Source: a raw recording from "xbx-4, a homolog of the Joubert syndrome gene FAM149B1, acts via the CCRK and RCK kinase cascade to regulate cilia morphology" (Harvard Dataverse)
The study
The authors film GFP-tagged XBX-4, the worm homolog of the Joubert syndrome protein FAM149B1, in sensory cilia of live wild-type and dyf-18 mutant worms. DYF-18 is the worm CCRK kinase. The deposit also holds kymographs and particle velocity measurements.

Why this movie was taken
It is one of many recordings of amphid, phasmid and AWA cilia made to follow XBX-4::GFP over time. This one is a dyf-18 mutant tail, imaged at the phasmid cilia. Grey is XBX-4::GFP, probably expressed from the xbx-4 promoter (inferred from the file name); dendrites and tissue autofluorescence may also appear. One channel, single focal plane, full field 512 x 512 px, 0.133 µm per pixel; 335 frames 0.301 s apart, 0 to 100.5 s. No stimulus is recorded; age, immobilisation and orientation are unknown. Light smoothing, fixed contrast with gamma 0.72 (brightest spots may clip), no bleach correction. The stack was probably motion-aligned, so shifting black edges and whole-image jumps or rotations can be artefacts. The deposit includes recordings used for kymographs and others filed as not moving or discarded; which group this belongs to is not stated.

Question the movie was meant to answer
Does XBX-4::GFP move along phasmid cilia in a dyf-18 mutant, and if so, in which direction and how fast?

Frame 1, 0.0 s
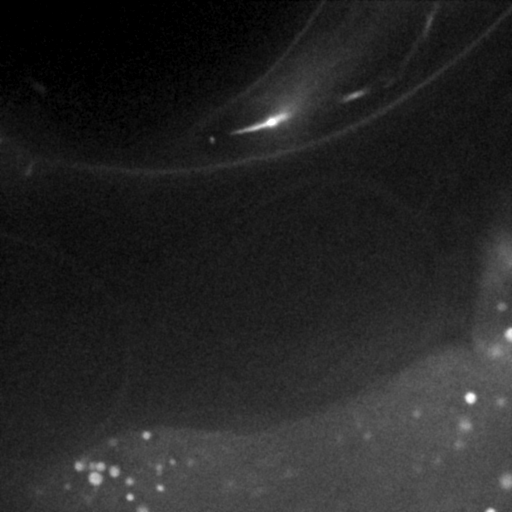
The phasmid sensory neurons PHA and PHB send dendrites toward the tail tip, each ending in a cilium exposed to the outside through the cuticle. In wild-type worms, kinesin-II and OSM-3 carry intraflagellar transport (IFT) trains outward along the axonemal microtubules, and dynein-2 returns them. DYF-18 (CCRK) activates the kinase DYF-5, and together they restrain cilium length, partly through IFT (PMC9391949). The experiment asks whether XBX-4 still travels along the cilium without DYF-18, and which way.

Here XBX-4::GFP is concentrated in a streak about 8 µm long, close to the usual length of a phasmid cilium (PMC11043347). It thins toward the tail tip, so that end is probably distal. The intense spot partway along could be the ciliary base, a local accumulation or overlapping PHA and PHB cilia; one focal plane cannot decide. The shorter, dimmer streak farther from the tip lies almost in line with the first, so it may be part of a dendrite coming back into focus, or another cilium.

The tail rests against the ridged cuticle of a gravid stretch of body, either the same worm's curled midbody or a second worm. Two faint rounded outlines, the complete one about 30 µm across, are probably embryos in its uterus, and the bright round bodies beyond them are probably autofluorescent gut granules. The gut is therefore not the tissue next to the cilium. XBX-4 is present in what appears to be a cilium, but one frame cannot distinguish moving from stationary protein.

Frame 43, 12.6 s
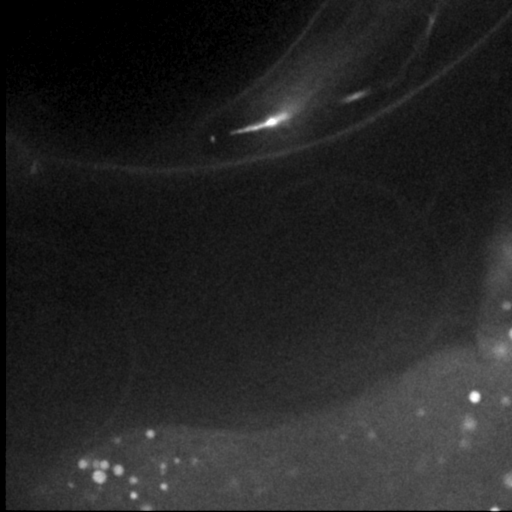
XBX-4 begins to move outward along the phasmid cilium, faintly and slowly, past a pool that stays put. Between about 3 and 12 s a weak enrichment in the distal stretch advances from roughly 1.7 to 3.3 µm beyond the pool, at about 0.2 µm/s. The pool, the tapered end and the dot beyond it keep their spacing meanwhile, so the enrichment travels along the cilium and not with the body. Movement toward the tip suggests a kinesin-2-driven train, though no motor is labelled here.

This is slow compared with wild-type IFT, about 0.7 µm/s in middle and 1.15 µm/s in distal segments of amphid cilia (PMC2268012). It is closer to kinesin-II crossing the transition zone of wild-type phasmid cilia, at 0.1 to 0.35 µm/s (PMC11043347). The pool is no passing train; it is more likely a lasting store at the ciliary base or where cilia overlap, anchored or constantly replenished.

The gut granules all shift together by about 0.6 µm relative to the cilium, so they are not being transported. The tail itself creeps about 0.8 µm toward its tip, sliding along the gravid body, and alignment holds the cilium in place. The thin strand leading toward the second streak is probably dendrite.

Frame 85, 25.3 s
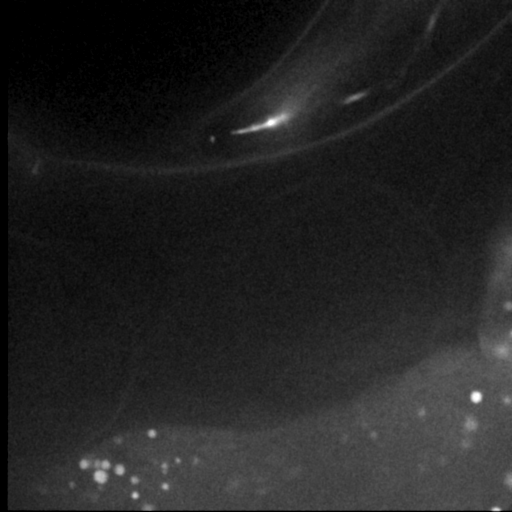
A second wave of XBX-4 moves outward along the phasmid cilium while the pool stays in place. A faint enrichment leaves the neighbourhood of the pool near 12 s and advances from about 1.4 to 2.5 µm by 20 s, at roughly 0.15 µm/s. It then continues to about 4 µm by 25 s at nearer 0.3 µm/s, so it probably speeds up as it leaves the basal region. In wild-type phasmid cilia, too, kinesin-2 moves slowly across the transition zone and faster beyond it (PMC11043347), but this enrichment remains slow well past the 1 µm where that zone normally ends, if the pool marks the base. No matching inward movement can be distinguished.

The pool's persistence for 25 s shows a large fraction of XBX-4 that is anchored or replaced as fast as it leaves. The isolated dot about 2.5 µm beyond the tip also stays put, so it is not a train leaving or entering; it could be a distal fragment of cilium in focus or autofluorescence at the phasmid opening.

The second streak and its probable dendrite look slightly fainter, while the gut granules keep their brightness. Bleaching of GFP or a small focus change explains this more simply than XBX-4 leaving the cilium.

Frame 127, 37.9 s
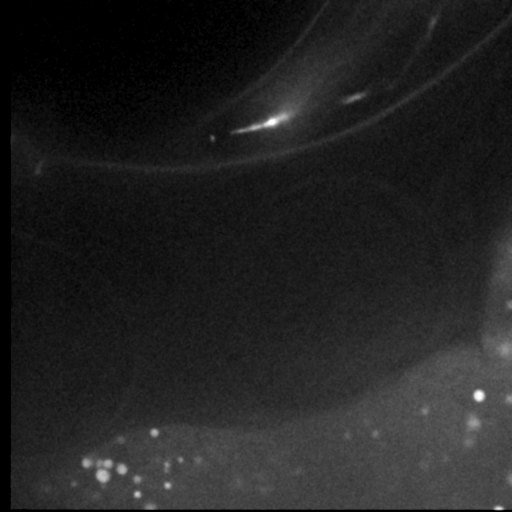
XBX-4 transport is at its weakest so far in the phasmid cilium. A faint enrichment creeps outward close to the pool, from about 1.4 to 2.2 µm between 29 and 37 s, at only about 0.13 µm/s, and nothing clear crosses the outer half of the distal stretch. Traffic therefore seems to be intermittent, or its trains often too faint to follow, while the pool, the taper and the dot beyond it do not move.

The thin strand toward the farther streak, probably dendrite, looks slightly clearer again. This favours a small focus change over bleaching for its earlier dimming, and argues against XBX-4 loss.

The gut granules shift together by about 0.4 µm relative to the cilium, as does the image border, so they stayed nearly still on the camera while the tail crept slightly toward its tip along the gravid body. This is body movement, probably muscular or from settling, not transport inside cells.

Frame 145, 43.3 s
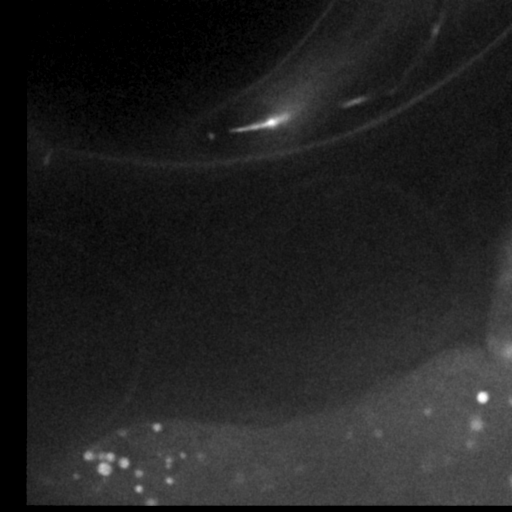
The clearest XBX-4 train so far runs outward along the phasmid cilium, just before the body moves. From about 37.5 to 43 s an enrichment, locally some 15% brighter than usual, advances from 2.3 to 3.5 µm beyond the pool, at roughly 0.2 to 0.3 µm/s. The pool and the tip keep their places, and most of the advance precedes the body movement, so sliding or realignment cannot have made it. Outward travel on its own suggests a kinesin-2 cargo or train component, moving several times slower than wild-type trains usually do.

The body movement comes mostly in the last second, when the cilium slides about 2 µm on the camera and is realigned. The cilium, distal dot and second streak turn together by about 2°, the gut granules of the gravid stretch somewhat less, so the worm probably flexed through a small muscle contraction; passive slippage is possible. Unlike the earlier creep, this one carries the neighbouring gut and embryos too.

The thin strand is now easier to follow toward the second streak, supporting dendrite that leads into it. Its bright swelling moves just as the turning tissue predicts, so it shows no transport along the dendrite.

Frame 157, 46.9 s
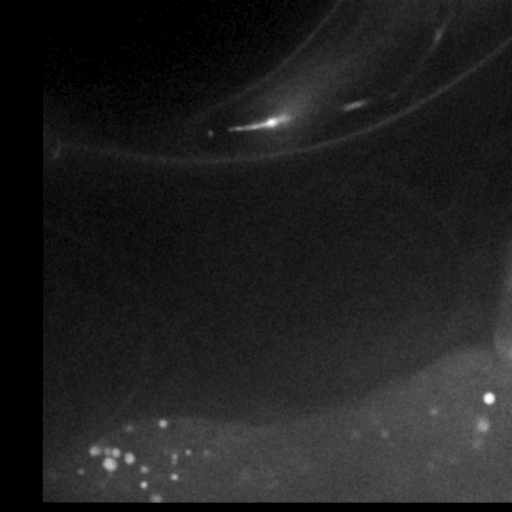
The dyf-18 tail keeps flexing but is settling, while XBX-4::GFP stays put within the phasmid cilium. The cilium slides another 2 µm or so on the camera toward the tail tip. Cilium, distal dot, second streak and dendritic swelling again turn together by about 2°, and the gut granules turn by only about 1° and lag by roughly 0.9 µm. The tail thus slides along the gravid stretch while both are being moved, probably in the decaying phase of the same muscle contraction or of passive slippage.

At up to about 0.8 µm/s, this body movement overlaps wild-type IFT speeds, so only movement relative to the cilium can count as transport. None stands out during these 3.6 s: the enrichment that was moving outward is lost near the tapered end, where steady label is brighter, and no new one leaves the pool. The strand joining second streak and swelling dims, more likely because bending takes it out of focus than because XBX-4 leaves.

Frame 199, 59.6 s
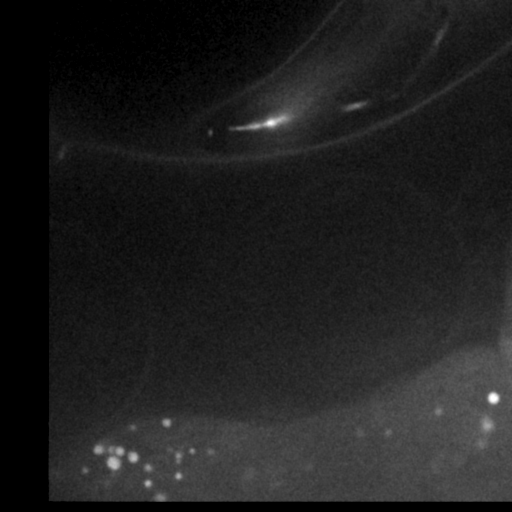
The dyf-18 tail comes to rest, and outward XBX-4 movement becomes visible again in the phasmid cilium. The cilium creeps about another 0.8 µm toward the tail tip on the camera, nearly all of it in the first 2 s, and then holds still for about 10 s. The gut granules of the gravid stretch follow only about a quarter of that distance, so the tail again slides along it. This fits a muscle contraction or slippage that has run its course.

With the body still, a very faint enrichment probably moves outward between about 48 and 53 s. A clearer one sets out near 57.5 s, 2.4 µm beyond the pool, and is 2.7 µm out by the end of the interval, still at only about 0.2 µm/s. The flex has therefore neither emptied the cilium nor stopped the traffic, and since the body is at rest, slow outward movement is a property of the cilium and not of sliding tissue.

The pool, the tapered distal stretch and the dot beyond the tip stay in place. The strand between the second streak and the swelling is clearer again, supporting the earlier reading that it had tilted out of focus rather than lost XBX-4.

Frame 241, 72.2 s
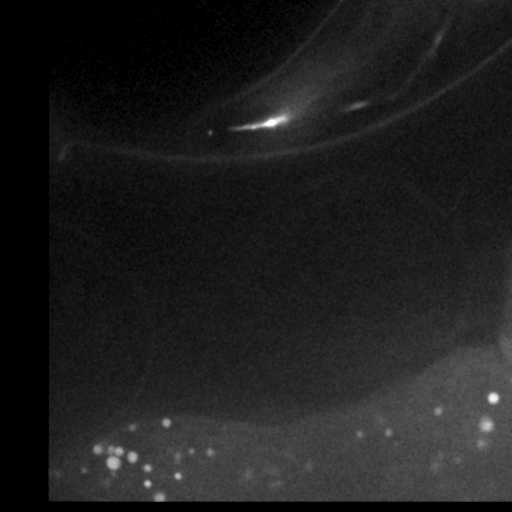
XBX-4 keeps moving outward along the phasmid cilium of the resting dyf-18 tail. The enrichment already under way continues to about 3.7 µm beyond the pool by 63.5 s, at roughly 0.23 µm/s, and another crosses the outer stretch from about 70 s, a little faster. As before, no inward counterpart can be distinguished.

Near 64.4 s the pool and the stretch on its dendrite side brighten together within about half a second, rise once more near 66 s, and then stay bright. XBX-4 delivery does not explain this: the whole basal region changes at once, faster than the enrichments travel, and the outer distal stretch dims at the same moment. Over the same seconds some gut granules sharpen while others blur slightly. Such opposite changes in distant tissues point to a different depth coming into focus, through a refocus, a small body roll or focus drift, rather than XBX-4 gain or loss.

The base and the distal stretch therefore probably lie at slightly different depths. The pool's apparent brightness depends on that depth, so neither its slow fading before 64 s nor its jump can measure XBX-4 content.

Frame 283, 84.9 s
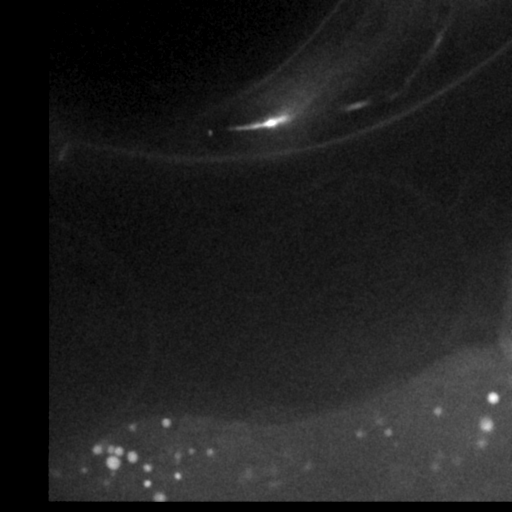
Outward XBX-4 movement in the phasmid cilium fades during this quiet interval. The enrichment seen at its start is still advancing, from about 3.4 to 3.7 µm beyond the pool by 73.5 s, and a fainter outward one may follow between about 75 and 80 s; after that none can be told from noise. The gut granules hold both position and focus, so neither body movement nor depth change makes or hides these events. The pool, the tapered stretch and the dot beyond the tip show no lasting change.

Traffic remains slow and one-sided: outward trains are detectable, inward ones are not. Inward trains could still pass unseen, because dynein-2 return is usually fast, near 1 µm/s, and a train only 10 to 20% brighter than the steady label would be lost at that speed.

The XBX-4-labelled distal end neither grows nor shrinks. DYF-18 restrains cilium length in other work, but any effect of its loss on length probably builds up over hours of development, so a stable tip here says little about that role.

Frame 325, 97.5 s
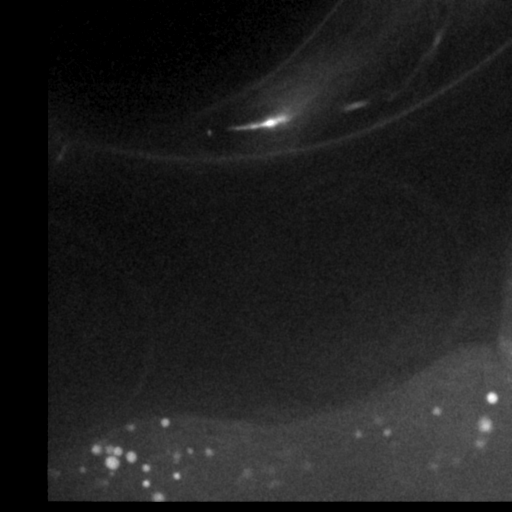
The phasmid cilium nears the end of the recording with the same lasting XBX-4 pool and tapered distal stretch, and outward traffic can no longer be separated from noise. The distal stretch is now about a quarter dimmer than at the start, through bleaching and the change of depth, so trains like the earlier ones would be harder to see; their absence does not show that transport has stopped. Cilium, dot, second streak and gut granules shift together by only about 0.15 µm, so the tail is neither flexing nor carrying protein along. The strand to the dendritic swelling fades slightly, within its earlier focus-related variation.

XBX-4 in this cilium thus behaves as two populations: a large pool that has outlasted one body flex and is anchored or exchanging in balance, and a small mobile fraction seen moving outward at about 0.15 to 0.3 µm/s. Loss of DYF-18 might slow the trains, since work on DYF-5, which DYF-18 activates, reports slower kinesin-2 motors in its absence (cited in PMC9391949), but this recording alone cannot attribute the slowness to the mutation. Photobleaching the pool would separate anchoring from exchange.

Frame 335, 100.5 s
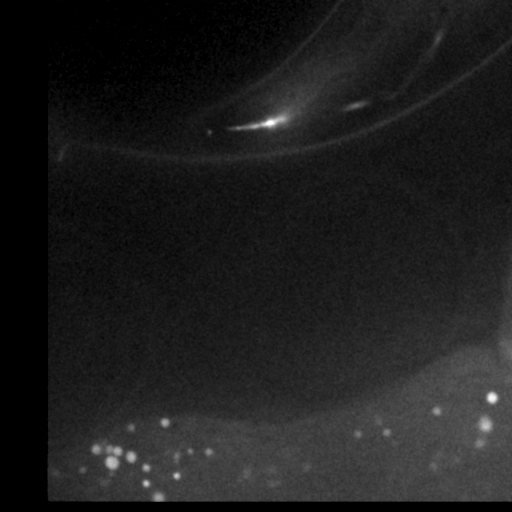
The phasmid cilium of this dyf-18 mutant does not visibly change in the last 3 s: XBX-4::GFP keeps its pool, its tapered distal stretch and the dot beyond the tip, and the gut granules stay still with it. No enrichment moves along the distal stretch in either direction. At the slow outward speed seen earlier, about 0.2 to 0.3 µm/s, a train would advance less than 1 µm in this time, so a pause this short says little about traffic of that kind.

A bright train at wild-type speed would cover about 1.5 to 4 µm, a large part of the cilium, yet none appears. The thin distal stretch is the most telling place, because a train there stands out from less stationary protein than in the pool, which is partly clipped. The recording therefore ends with most XBX-4 anchored or exchanging in balance, and with the slow outward fraction not visible at this moment.

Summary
In PHA and PHB phasmid neurons, kinesin-II and OSM-3 carry IFT trains to the ciliary tip and dynein-2 returns them. In other work, DYF-18 activates DYF-5, and the two restrain cilium length (PMC9391949). In this dyf-18 mutant, XBX-4::GFP labels a phasmid cilium, and possibly part of its dendrite, as a streak about 8 µm long. Most of it is a lasting pool partway along and a tapering distal stretch, anchored or replaced as fast as it leaves. A small fraction moves: faint enrichments travel slowly outward along the distal stretch, most clearly at 3 to 12, 12 to 25, 37.5 to 43, 57.5 to 63.5 and about 70 to 73.5 s.

The tail lies against a gravid stretch of body with probable embryos and gut. It crept along it before about 42 s, flexed most between roughly 42 and 48 s, and was nearly still by about 50 s; muscle contraction or passive slippage could explain this. The XBX-4 pattern and the outward traffic survived it. Brightness jumps near 64 to 66 s coincided with gut granules going in and out of focus, so they do not show XBX-4 gain or loss.

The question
Yes: XBX-4::GFP moves along this dyf-18 cilium, outward, at about 0.15 µm/s near the pool and 0.2 to 0.3 µm/s farther out. The clearest case, at 37.5 to 43 s, advances from 2.3 to 3.5 µm beyond the pool, mostly before the body slides, while the pool and tip stay in place. Outward movement stands well above inward movement and above the same frames in shuffled order, and is absent from the second streak. After about 80 s nothing rises above noise. No inward movement could be distinguished, but fast inward trains less than about 20% brighter than the steady label would escape. Bright outward trains at wild-type speed are unlikely.

These speeds are below the 0.74 and 1.15 µm/s of an IFT protein in wild-type amphid middle and distal segments (PMC2268012), and resemble kinesin-II crossing the wild-type transition zone (PMC11043347). In one wild-type recording of the same protein, outward movement just beyond the pool was faster, near 0.6 µm/s; a second wild-type recording and another dyf-18 one showed no clear direction. Slowing by loss of DYF-18 is therefore plausible but not established by one movie.

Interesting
1. The XBX-4 pool lies about 5.5 µm from the distal end, with label continuing about 2.5 µm on its dendrite side, and moving XBX-4 is seen only on the distal side. It could mark the ciliary base, a site within the cilium, or overlapping PHA and PHB cilia. The position is clear, its identity is not. Co-labelling transition-zone and IFT proteins in z-stacks would tell, and photobleaching would measure exchange.

2. A dot about 2.5 µm beyond the tip keeps its spacing and turns with the cilium during the flex, and small dots lie beyond the tip in another dyf-18 recording too. It is probably attached to the same tissue: perhaps a distal ciliary fragment, shed material held at the opening, or autofluorescence. Confidence is low; a membrane marker and an unlabelled control would separate these.

3. A swelling about 14 µm from the second streak, along its probable dendrite, also stays put. The second streak lies nearly in line with the cilium, so it may be the same dendrite in focus again or another cilium. The swelling could be a stalled XBX-4 carrier or a dendritic varicosity. Its stability is fairly sure, its nature is a guess. A dendrite-filling marker and a wild-type comparison would test it.

